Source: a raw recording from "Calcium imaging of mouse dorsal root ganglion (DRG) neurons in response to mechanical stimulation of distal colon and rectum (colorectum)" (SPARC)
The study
Mouse colorectum, spinal nerves and T12 to S1 dorsal root ganglia (DRGs) are kept alive together ex vivo in 32-34°C Krebs solution. Colorectal endings are stimulated mechanically (distension, mucosal shear), then chemically, to find which DRG neurons respond and where they lie.

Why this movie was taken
It is one of many recordings, several from this ganglion, collected to survey colorectal afferents; nobody chose it for what it shows. It films the L6 DRG of mouse 20200206 (female, 16.7 weeks, saline group). VGLUT2 sensory neurons express GCaMP6f (brighter when calcium rises). Only a small share of a ganglion's neurons serve the colon. The stimulus, read from the file name, is probably graded distension (steps from 15 to 60 mmHg); onset times are not recorded. Top: widefield fluorescence, reduced in size. Bottom: same field, aligned, each spot's rise over baseline relative to its surroundings (black none, white 5%), lightly smoothed. It hides field-wide changes; focus shifts, movement or debris can light it up, and rings or crescents are probably dust. 175 frames, about 0-35 s (timed from this mouse's other recordings), one in 12 kept, so brief events may be missed. Scale unknown.

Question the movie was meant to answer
Do any neurons in this ganglion change calcium during the recording, and if so, where and when?

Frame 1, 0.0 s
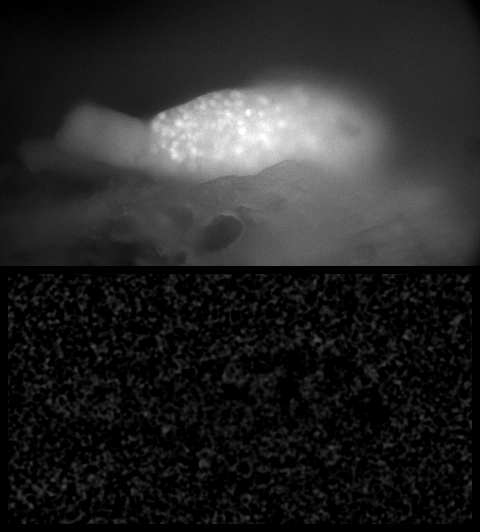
The L6 dorsal root ganglion houses the cell bodies of sensory neurons whose axons run out to pelvic targets, including the colorectum, and centrally into the spinal cord. When distension stretches the gut wall, mechanically gated channels depolarise the endings. The resulting spikes travel up the nerve and can invade the soma, where voltage-gated calcium channels open. GCaMP6f in the VGLUT2 neurons should then brighten within a fraction of a second of a burst and fade over roughly a second once firing stops and calcium is cleared, so a soma's brightness is an indirect readout of its spiking. The experiment asks which few neurons here carry that message, and whether they respond to low or only to high pressure.

Dozens of round somata crowd the end of the ganglion next to a nerve or root stump; the rest of the ganglion glows diffusely, probably because its neurons lie out of focus or deeper, so activity there would be harder to detect. Steady brightness differences between somata probably reflect indicator level, resting calcium and depth, and do not by themselves mean firing. The change map holds only fine noise across tissue and background alike, so no neuron stands out from its baseline yet.

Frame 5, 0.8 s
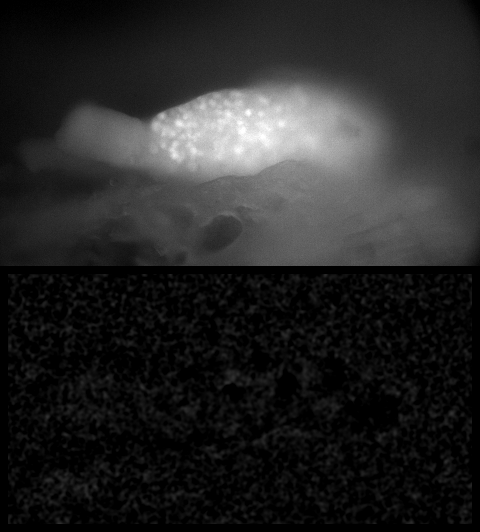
No neuron has produced a convincing calcium transient in this first 0.8 s, so the colorectal afferents among these cells are either silent, firing too sparsely to load the soma with detectable calcium, or out of focus. The somata keep their relative brightness, and the change map gains only very faint, broad patches, well below the 5% ceiling. One lies in the soma-rich part near the ganglion's upper edge and persists for several frames, but it has no sharp onset and sits beside a patch that shows no rise. That pairing fits a slight tissue shift or focus drift better than a burst, which should light up a single round cell abruptly. Similar haze over the nerve stump and over tissue outside the ganglion also argues against firing.

If distension has already begun, it has not visibly recruited any low-threshold neuron here; more probably this is still a pre-stimulus baseline, though the onset is unrecorded.

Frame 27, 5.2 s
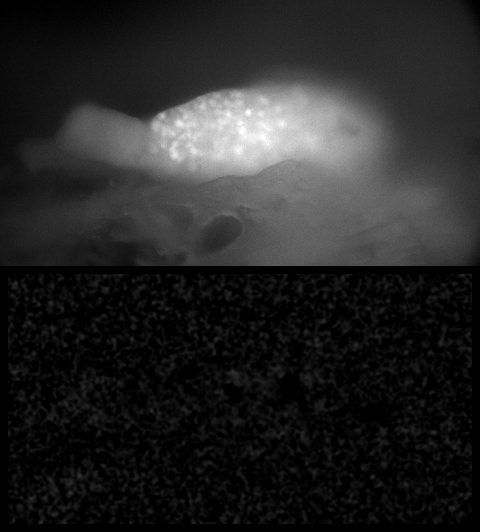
One neuron low in the soma-rich part may fire briefly, while the rest of the ganglion stays quiet. Its calcium jumps by about 1% at 2.2 s, within one or two kept frames, and fades over roughly 1-2 s. A GCaMP6f soma should give this fast rise and slower fall after one or a few spikes (in this preparation fluorescence usually returns to baseline in 1-2 s [PMC6513768]). The ganglion does not shift at that moment, but the rise is only a few times the noise and smaller than most single-spike signals, so it stays tentative.

Most DRG neurons fire little or not at all without a stimulus, because their spikes normally start at the peripheral endings, so silence in the other somata is what an unstimulated ganglion should show. No visible neuron has a sustained discharge above its baseline. The faint patch near the upper edge of the soma-rich part is weaker and has flickered without building up, as slight tissue or focus movement would make it do. If the colon is already being stretched, it has not recruited any sustained response here; a pre-stimulus baseline remains more likely.

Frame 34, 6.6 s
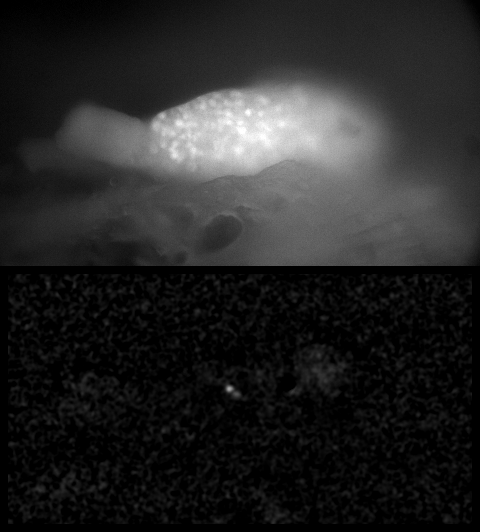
Several separate neurons respond almost together. Between 5.4 and 5.6 s calcium switches on in a soma in the middle of the soma-rich region and climbs by about 8% within a second; a smaller soma touching it rises by about 4% over the same time. A third neuron, near the nerve stump, starts within about 0.2 s of them but loads more slowly, reaching about 4% by 6.6 s. Spikes invading the somata and opening calcium channels would do this, and the different slopes probably reflect different firing rates and indicator levels.

Near-simultaneous onset in separated cells after 5 s of quiet suggests a shared peripheral drive, such as the first rise in gut pressure; that would make their thresholds low, but no stimulus trace confirms it. The ganglion shifts slightly at the same moment, by far less than a soma's width and too little to produce these rises, and resting somata stay as sharp as before.

A broad, weak rise over the blurred part could be out-of-focus neurons or movement. The sliver beside the no-rise area there has begun a real local rise, about 2% by 6.6 s, so it may be another neuron joining.

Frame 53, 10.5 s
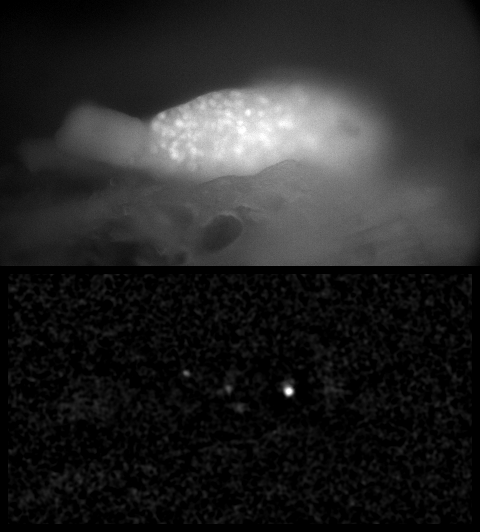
The responding neurons now follow different time courses, although their responses began close together. The first responder peaks near 8.5% around 7 s and eases to about 6% by 10.5 s while its neighbour falls from about 4% to 2.5%, as adapting endings would. The neuron near the nerve stump climbs until about 9.7 s, to nearly 10%, then drops to about 7%.

The strongest neuron, between the soma-rich end and the blurred part, loads gradually: its calcium climbs from about 6.5 s, reaches 9-10% by 8.5 s and holds at 10-11%. Such a sustained rise suggests continued firing, with calcium entry keeping pace with clearance. From about 9.5 s a second rise begins on its upper side and reaches about 6%; the original core does not shift, so a touching neuron is probably being recruited later in the same response.

The neuron low in the soma-rich part gives two more brief rises, near 8.6-9.3 s and from 10.5 s, resembling sparse spikes. The broad haze recedes without resolving into cells. A common stretch reaching endings with different thresholds and adaptation rates would fit, but pressure is not recorded.

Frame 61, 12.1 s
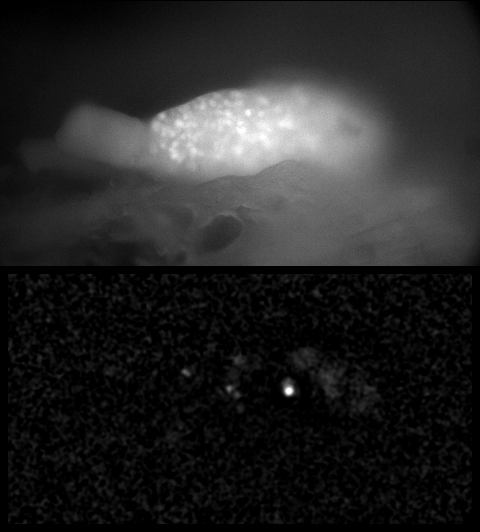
All the responding neurons dip together and then recover together. Their calcium falls to a minimum at about 11.3-11.5 s: the stump neuron to 4%, the first responder to 5%, its neighbour to 1%, the strong neuron to 8.5% and the partner above it to under 4%. By 12.1 s every one is rising again, the partner to 7% and the strong neuron to over 11%. None falls fully to baseline except nearly the neighbour.

A shared pause in firing explains this well. The first responses began about 5 s before the fall, and in this preparation distension has been applied as 5 s pressure steps [PMC6513768], so the gut may have been released and stretched again, though no pressure trace confirms it. The haze over the blurred part returns at the same time. Distension can tug on the attached nerve, so movement may accompany the volley, but the shift measured is far too small to account for the changes in these somata.

The faint patch appearing near the upper edge of the soma-rich part is different: it sits on a steep brightness edge, where a small shift is enough to create it.

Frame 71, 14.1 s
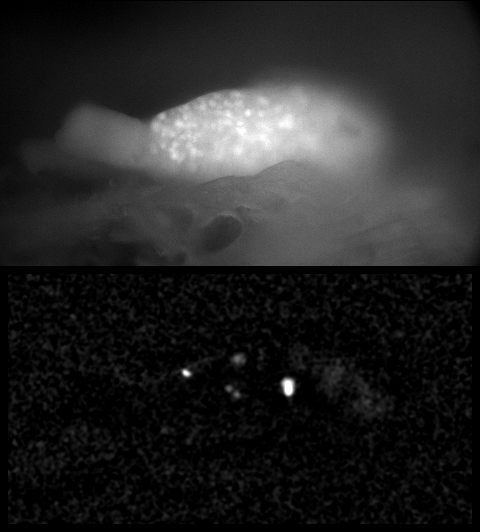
A second wave of activity strongly recruits the neuron touching the strong one. The upper partner's calcium climbs from about 7% to 13% by 14.1 s, most of it within a second, while the lower core rises only from about 11% to 14% and stays in place. Two foci rising by different amounts fit two neurons better than one soma shifting, and both now lie beyond the change map's ceiling.

The neuron near the nerve stump also exceeds its first response, reaching about 12% by 13.9 s. The first responder and its neighbour hold steady near 6.5% and 4.5-5%, no more than before, so the second drive adds firing in some afferents but not in all. Higher pressure recruiting less sensitive endings would do this, but the pressure is unknown. The neuron low in the soma-rich part gives another rise of about 2% at 12.3-13.1 s and then falls silent, like a short burst.

A thin line along the ganglion's margin and the patch near its upper edge mark a small tissue shift. That shift is a minor fraction of a soma's width and explains little of the stump neuron's rise, so the rise is probably neuronal.

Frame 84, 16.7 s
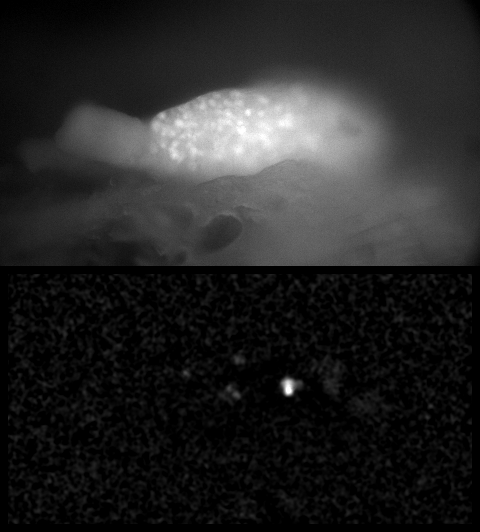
The neuron near the nerve stump slows while the others keep firing. Its calcium falls by half, from about 12% to 6%, between 14.1 and 16.7 s, with a brief rebound around 15.7 s, whereas the first responder and its neighbour hold near 7% and 4% until about 16.3 s. Independent adaptation of one ending explains this better than movement, which would act on all of them; the margin line also stays while the spot falls.

The two adjoining neurons keep their calcium high, easing only from about 14% to 11.5% in the core and from 13% to 11% in the upper partner. Continued slowly adapting firing is the most likely cause, because in this preparation somatic fluorescence usually recovers within 1-2 s once spikes stop [PMC6513768].

A faint side lobe, about 3%, emerges beside the upper partner. It could be a third neuron or light from a deeper cell, and it is too weak to decide. Near 16.7 s the first responder begins to fall as well and the margin line disappears, so the shared drive may be starting to drop.

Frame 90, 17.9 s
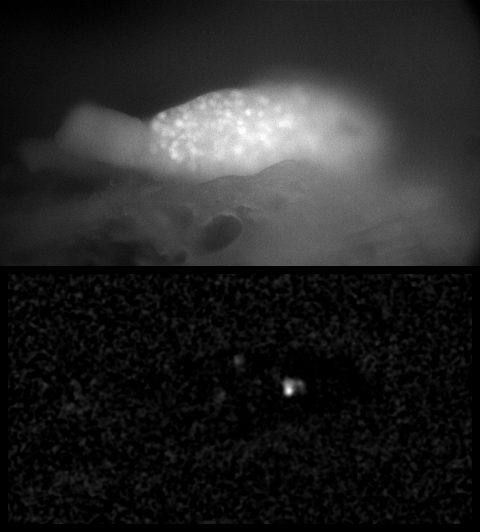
The responders enter a second shared decline. Within about a second the first responder falls from 6% to under 3%, its neighbour from 4% to about 2%, the stump neuron from 6% to 3%, the strong core from 11% to 9% and its upper partner from 11% to 8.5%. All remain above their starting level, so firing has slowed or paused rather than the signals vanishing, and clearance now outpaces entry. The pause begins about 5 s after the last shared rise, which again fits release of a pressure step, although the pressure is not recorded.

The small cells lose most of their signal while the adjoining pair keep most of theirs. They may clear calcium faster, or the pair may still be firing at a lower rate.

The side lobe does not share the decline and stays near 3%, so it stands out more as its neighbours dim. Its independence hints at a third, adjoining neuron. However, the haze over the blurred part has given way to a no-rise area on that side, so a small focus change could also preserve it.

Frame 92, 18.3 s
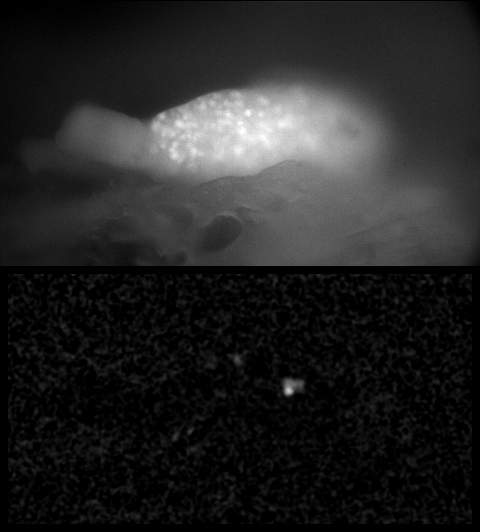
The shared decline reaches its lowest point and begins to turn. The strong core bottoms near 8% and its upper partner just under 8%, both lower than at 17.9 s and still compact and in place, while the first responder already recovers from about 2.5% to 4% and the stump neuron stops falling at about 3% and edges up by 18.3 s. The pair has therefore lost some 40% of its earlier calcium without approaching baseline, as expected if firing paused only briefly, for about the time GCaMP6f needs to fade.

Recovery starts first in the small cells, which suggests that the drive is returning and that the slower loading of the pair simply lags. The side lobe stays near 3%, unchanged while its neighbours dip, so it looks weaker only in shape and its origin remains open.

The tissue also shifts slightly: two slivers appear along the ganglion's lower margin. They are too thin and too close to the edge to count as responders, and a shift of this size changes the somata very little.

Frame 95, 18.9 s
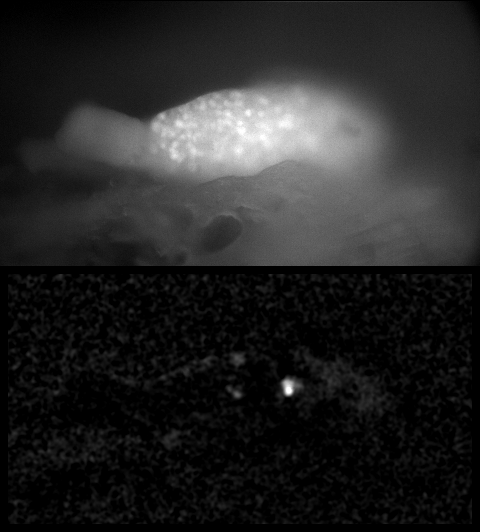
All the responding neurons load again together, a third shared rise. Between 18.3 and 18.9 s the first responder climbs from 4% to nearly 6%, its neighbour from 2.5% to 5%, the stump neuron from 3.5% to over 5%, the strong core from 8% to 11% and its upper partner from under 8% to 10%. Shared onsets have now come near 5.5, 11.8 and 18.3 s, about 6.5 s apart. That regularity is hard to get from drifting tissue or from independent spontaneous firing; 5 s pressure steps with short gaps would produce it, and this preparation has been stimulated with such steps [PMC6513768].

The haze over the blurred part and the thin line along the upper margin return too. A stretched colon can pull on the nerve and ganglion, so tissue movement probably accompanies each volley. The line marks a shift of only a small fraction of a soma, too little to light the somata.

The side lobe stays at about 3% and only looks fainter beside its brightening neighbour, so it neither gains nor loses support as a third neuron.

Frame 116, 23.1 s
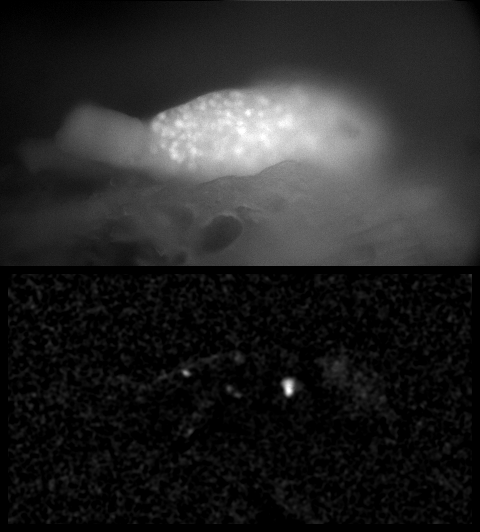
The third response continues for more than 4 s, and its neurons behave differently. The stump neuron builds up from 5% at 18.9 s to around 8% and fluctuates there, so its firing is probably continuing in bouts. The first responder and its neighbour hold near 6% and 4-5% as a steady pair, consistent with slowly adapting afferents.

The two adjoining neurons begin to part. Both peak around 20 s, near 12%, but the lower core then eases to about 10% while the upper partner keeps about 11%; taking their overlap into account, the core loses about a quarter of its signal and the partner almost none. Different adaptation in two touching cells would produce this, and one soma changing focus would not easily do so.

The side lobe peaks near 3.5% around 20 s and falls to 2% by 22 s while the upper partner holds, as a weak third neuron or a deeper cell drifting through focus might do. The low neuron gives one small rise, about 1%, at 19.3 s. A faint streak low in the soma-rich part at 23.1 s is too brief to count.

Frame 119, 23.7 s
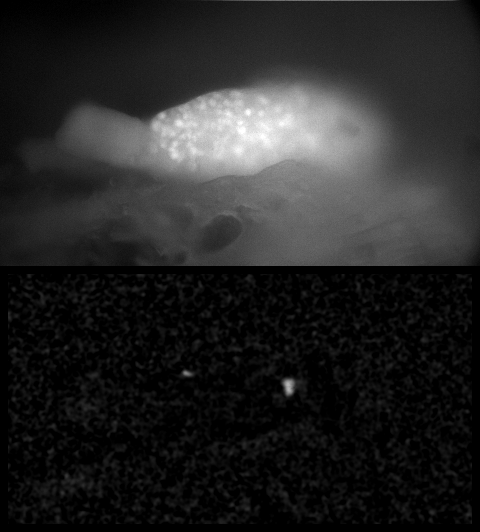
A third shared decline begins, almost 5 s after the last shared rise. Within 0.6 s the strong core drops from about 10% to 7% and its upper partner from 11% to 9%, while the first responder falls from 6% to 4% and its neighbour from 4% to 3%. Calcium clearance outpacing entry after firing slows would do this in all of them, and the timing again suits the release of a pressure step.

The core loses proportionally more than the partner above it, extending the separation already visible, so the two probably have different firing or different clearance. The stump neuron barely changes, staying near 7.5%, so it may stop firing later or be sustained by a last burst.

The haze over the blurred part, the upper margin line and the faint low streak fade over the same 0.6 s as the ganglion shifts slightly. That movement is probably a companion of the pressure change. It is too small to account for the loss in the somata, and it cannot explain why one neuron holds while others fall.

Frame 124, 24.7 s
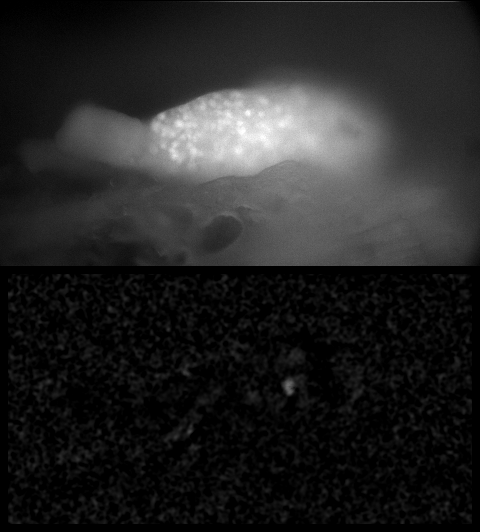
The shared pause deepens in every responder. The strong core reaches its lowest level since its first rise, just under 5%, and the upper partner about 7%; the first responder settles near 3.5%, its neighbour near 2% and the stump neuron near 5.5%. All bottom at about 24.3-24.7 s, 6 to 6.5 s after the previous trough, and none returns fully to baseline. Clearance of calcium during a brief halt in firing is the simplest reading, and the regular spacing favours a timed stimulus over random drift.

The stump neuron fades by about a quarter and begins later than the others. It is still clearly raised, so its bout has weakened rather than ended.

The core falls further than the partner above it, which keeps the case for two cells, although both decline together. The streak low in the soma-rich part and the haze above the strong neuron are too weak and diffuse to count as new firing. They mark a small tissue shift near the end of the pause.

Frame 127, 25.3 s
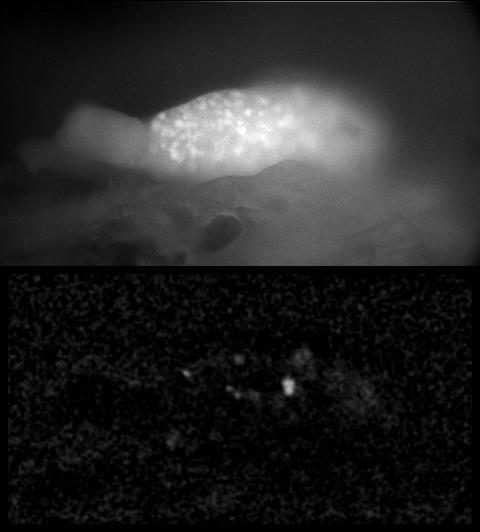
A fourth shared rise begins. From about 24.8 s the strong core recovers from 5% to 7% and the upper partner from 7% to over 9%, forming one compact, brighter rise by 25.3 s. The first responder climbs from 3.5% to 6% and its neighbour doubles to over 4% in the same half-second, and the stump neuron rises from under 6% to 7.5%. Renewed firing refills these somata together, about 6.5 s after the previous onset.

Four shared onsets at even spacing match four pressure steps, the number and 5 s length used in earlier work with this preparation (15, 30, 45 and 60 mmHg) [PMC6513768]. If the stimulus here was the same, the first responder, its neighbour, the stump neuron and the strong core have responded since the lowest pressure. The pressure itself is still not recorded.

The haze over the blurred part, the margin line and the patch near the upper edge return too, so the ganglion moves with each rise. The patch near the edge can be explained by that movement alone; the somata cannot.

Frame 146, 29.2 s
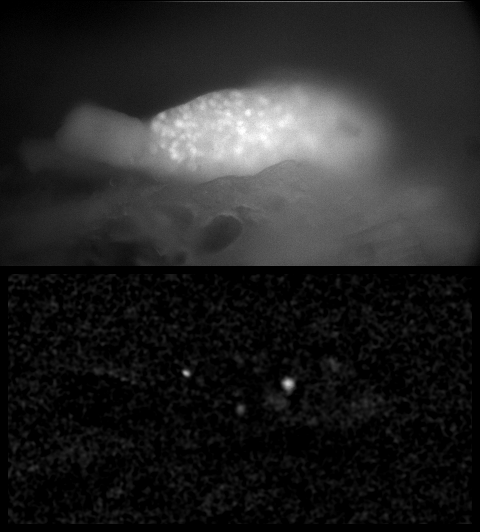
The two adjoining neurons finally diverge: the lower one loses its calcium while its upper partner stays loaded. Both build until about 27.4 s, the core to 9% and the partner to nearly 12%. The core then falls by half, to about 4%, by 29.2 s, whereas the partner keeps 10% and stays in place; allowing for overlap, the core has lost about three quarters and the partner almost nothing. The stump neuron and the partner remain active, so this drop is not a shared pause. Faster adaptation of the lower neuron's ending would do it, with calcium clearing after its spikes stop.

The stump neuron fires in two bouts, peaking near 9.5% at 27 s, dipping to 6% at 28.2 s and returning to 9% by 29.2 s. The neuron low in the soma-rich part fires again: brief rises at 25.9 s and 27.0 s (about 2.5%) fade within about a second, and another begins at 29.0 s. It and the stump neuron brighten together around 27.0 and again around 29.2 s, so they might share a drive. The first responder declines slowly from over 6% to 4.5%.

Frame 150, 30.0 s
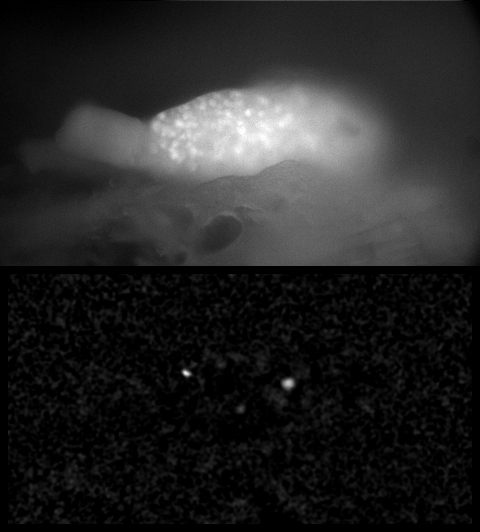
The neuron near the nerve stump is probably still firing: its compact calcium rise grows from about 9% to over 10% by 29.8-30.0 s. In the change map that is roughly two thirds of the ceiling, weaker than the strong pair at its peak. The line along the stump's upper edge and the haze over the blurred part fade meanwhile, and the ganglion barely moves, so the rise does not follow the tissue.

The upper of the two adjoining neurons stays loaded near 10%, only slightly dimmer, while the lower one loses the last of its own signal; what remains there is mostly light from its neighbour. Continued firing in one and clearance in the other remains the best reading.

The round rise low in the soma-rich part holds near 2%, longer than its earlier brief rises, so it is probably firing several spikes. It eases slightly as the stump neuron brightens, which argues against one shared volley driving both. The first responder and its neighbour keep declining, to about 3%, as adapting afferents would.

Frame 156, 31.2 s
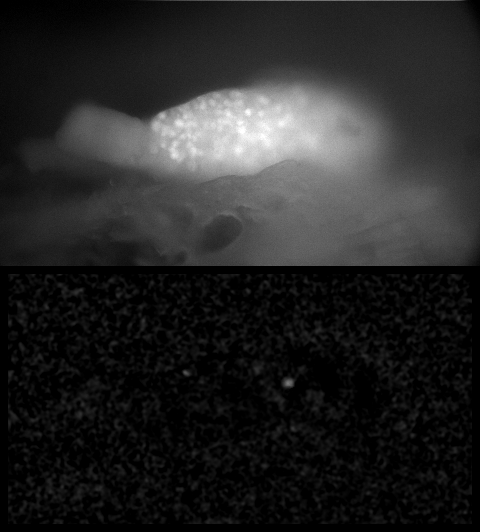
The main responders are losing calcium together, as after removal of a shared drive. From about 30 s the stump neuron falls from over 10% to 6% and the upper of the two adjoining neurons from nearly 10% to 7.4%. The round rise low in the soma-rich part is almost gone by 30.6 s, and the lower partner keeps only a small residue. The decline starts about 5 s after the fourth shared onset, and the ganglion returns towards its starting position, so the end of the last pressure step is the likely cause.

The two larger signals fall smoothly at similar proportional rates over the first second, with no abrupt loss that would suggest a cell leaving focus. In this preparation fluorescence usually recovers in 1-2 s [PMC6513768], yet both are still clearly raised, so some firing may continue or calcium may be cleared slowly.

The first responder is the exception: it reaches a low of about 2.5% at 30.6 s and is edging up again by 31.2 s. A no-rise area spreads through the blurred part beside the upper neuron, so a slow focus drift may still contribute there.

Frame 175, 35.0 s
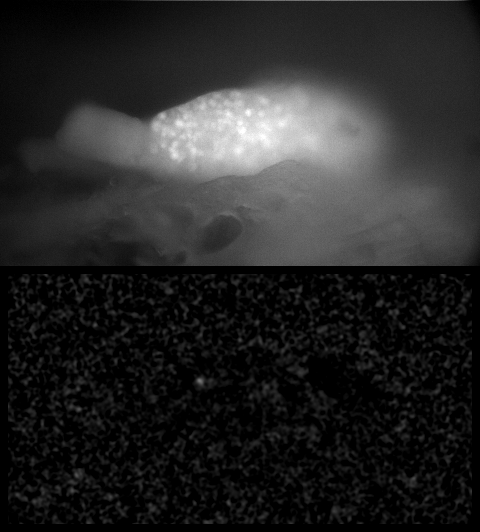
The sustained responders are recovering slowly, while the first responder fires once more. The upper of the two adjoining neurons declines smoothly from 7% to 4% by 35.0 s and the stump neuron from 6% to about 1%, each with a time constant near 3 s. That is slower than GCaMP6f recovery usually seen in this preparation (1-2 s [PMC6513768]), so declining after-discharge or slow calcium clearance is likely. The upper neuron is still above its starting level at the end, although the change map, with its no-rise area beside it, no longer shows it. The lower partner is back at baseline.

The first responder rises again, from about 3% to 5.5% between 31.2 and 33 s, holds until 34.0 s and falls back to 3% within about 0.6 s. No other responder joins it, so it is probably firing alone; contraction or recoil of the released gut could excite its ending, but this is a guess.

A different soma in the soma-rich part, near 1% since about 32.4 s, builds to 2.5% by 35.0 s. It may be starting to fire, but the rise is weak and unfinished. A patch at the edge of the no-rise area is probably movement.

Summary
DRG neurons carry gut signals as spikes. When stretch opens channels in an ending, spikes travel toward the spinal cord and can invade the soma, where calcium enters and GCaMP6f brightens. Most of about 60 visible somata showed no rise. After 5 s of quiet, a neuron in the soma-rich region, a smaller one touching it and one near the nerve stump began together at 5.4-5.6 s. A stronger one, between that region and the blurred part, followed from about 6.5 s, and a touching upper partner from about 9.5 s. Their calcium then rose and fell together in four waves, starting near 5.5, 11.8, 18.3 and 24.8 s and each lasting about 5 s. The strong lower neuron faded during the fourth wave (27.4-29.2 s); the others differed in adaptation, and the upper partner and stump neuron declined after about 30 s. Small tissue shifts and haze changes accompanied the waves.

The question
Yes, very probably: five somata changed calcium, by about 4-14% at their peaks. The clearest are the adjoining pair (25.3 s shows both), the first responder (6.6 s) and the stump neuron (14.1 s). The rises are far larger than the measured shift can produce, resting somata lost only about 2% of their contrast on average, and no dark surround balances the added light, so focus alone is an unlikely cause. The same sites also rose during mucosal shear in another recording at this level, without following the strong pulsed movement seen elsewhere in that recording. A neuron low in the soma-rich part probably fired sparsely (for example 10.7 and 27.0 s). The side lobe (18.3 s) and the late rise (35.0 s) are possible; the patch near the upper edge is explained by movement. No pressure trace exists, but the waves' number and duration match the four 5 s steps of 15, 30, 45 and 60 mmHg used earlier in this preparation [PMC6513768], and another distension recording of this ganglion shows the same 6.4 s spacing. Colonic origin is therefore likely, and thresholds probably low, but neither is proven.

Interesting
First, the responses do not grow steadily across the four waves: the first responder is largest in the first, the strong pair in the second. Adaptation, indicator differences or a drive that saturates early could do this. Confidence in the pattern: high; in the cause: low. A recorded pressure trace with steps in random order would separate pressure from history.

Second, the touching pair parts company: the lower neuron stops during the fourth wave while the upper keeps firing. Different adaptation in two afferents is likeliest; coupling through satellite glia is less so, since neuron-glia dye coupling was absent in 3-month-old mice [PMC9916822], slightly younger than this one. Confidence that two cells are active: moderate to high. Imaging at several depths with a calcium-independent label would test it.

Third, the same neurons seem to answer both distension and shear, as muscular-mucosal afferents do [PMC6513768]. Stretch caused by the shear flow itself is another explanation. Confidence: moderate. Probing the mucosa locally without distending the gut would tell.

Fourth, the first responder fires again alone at about 31-34 s, after the last wave. It could be excited by gut contraction or recoil, or be discharging spontaneously. Confidence that it is real: moderate; cause: low. Recording gut wall movement, then blocking contraction, would test this.

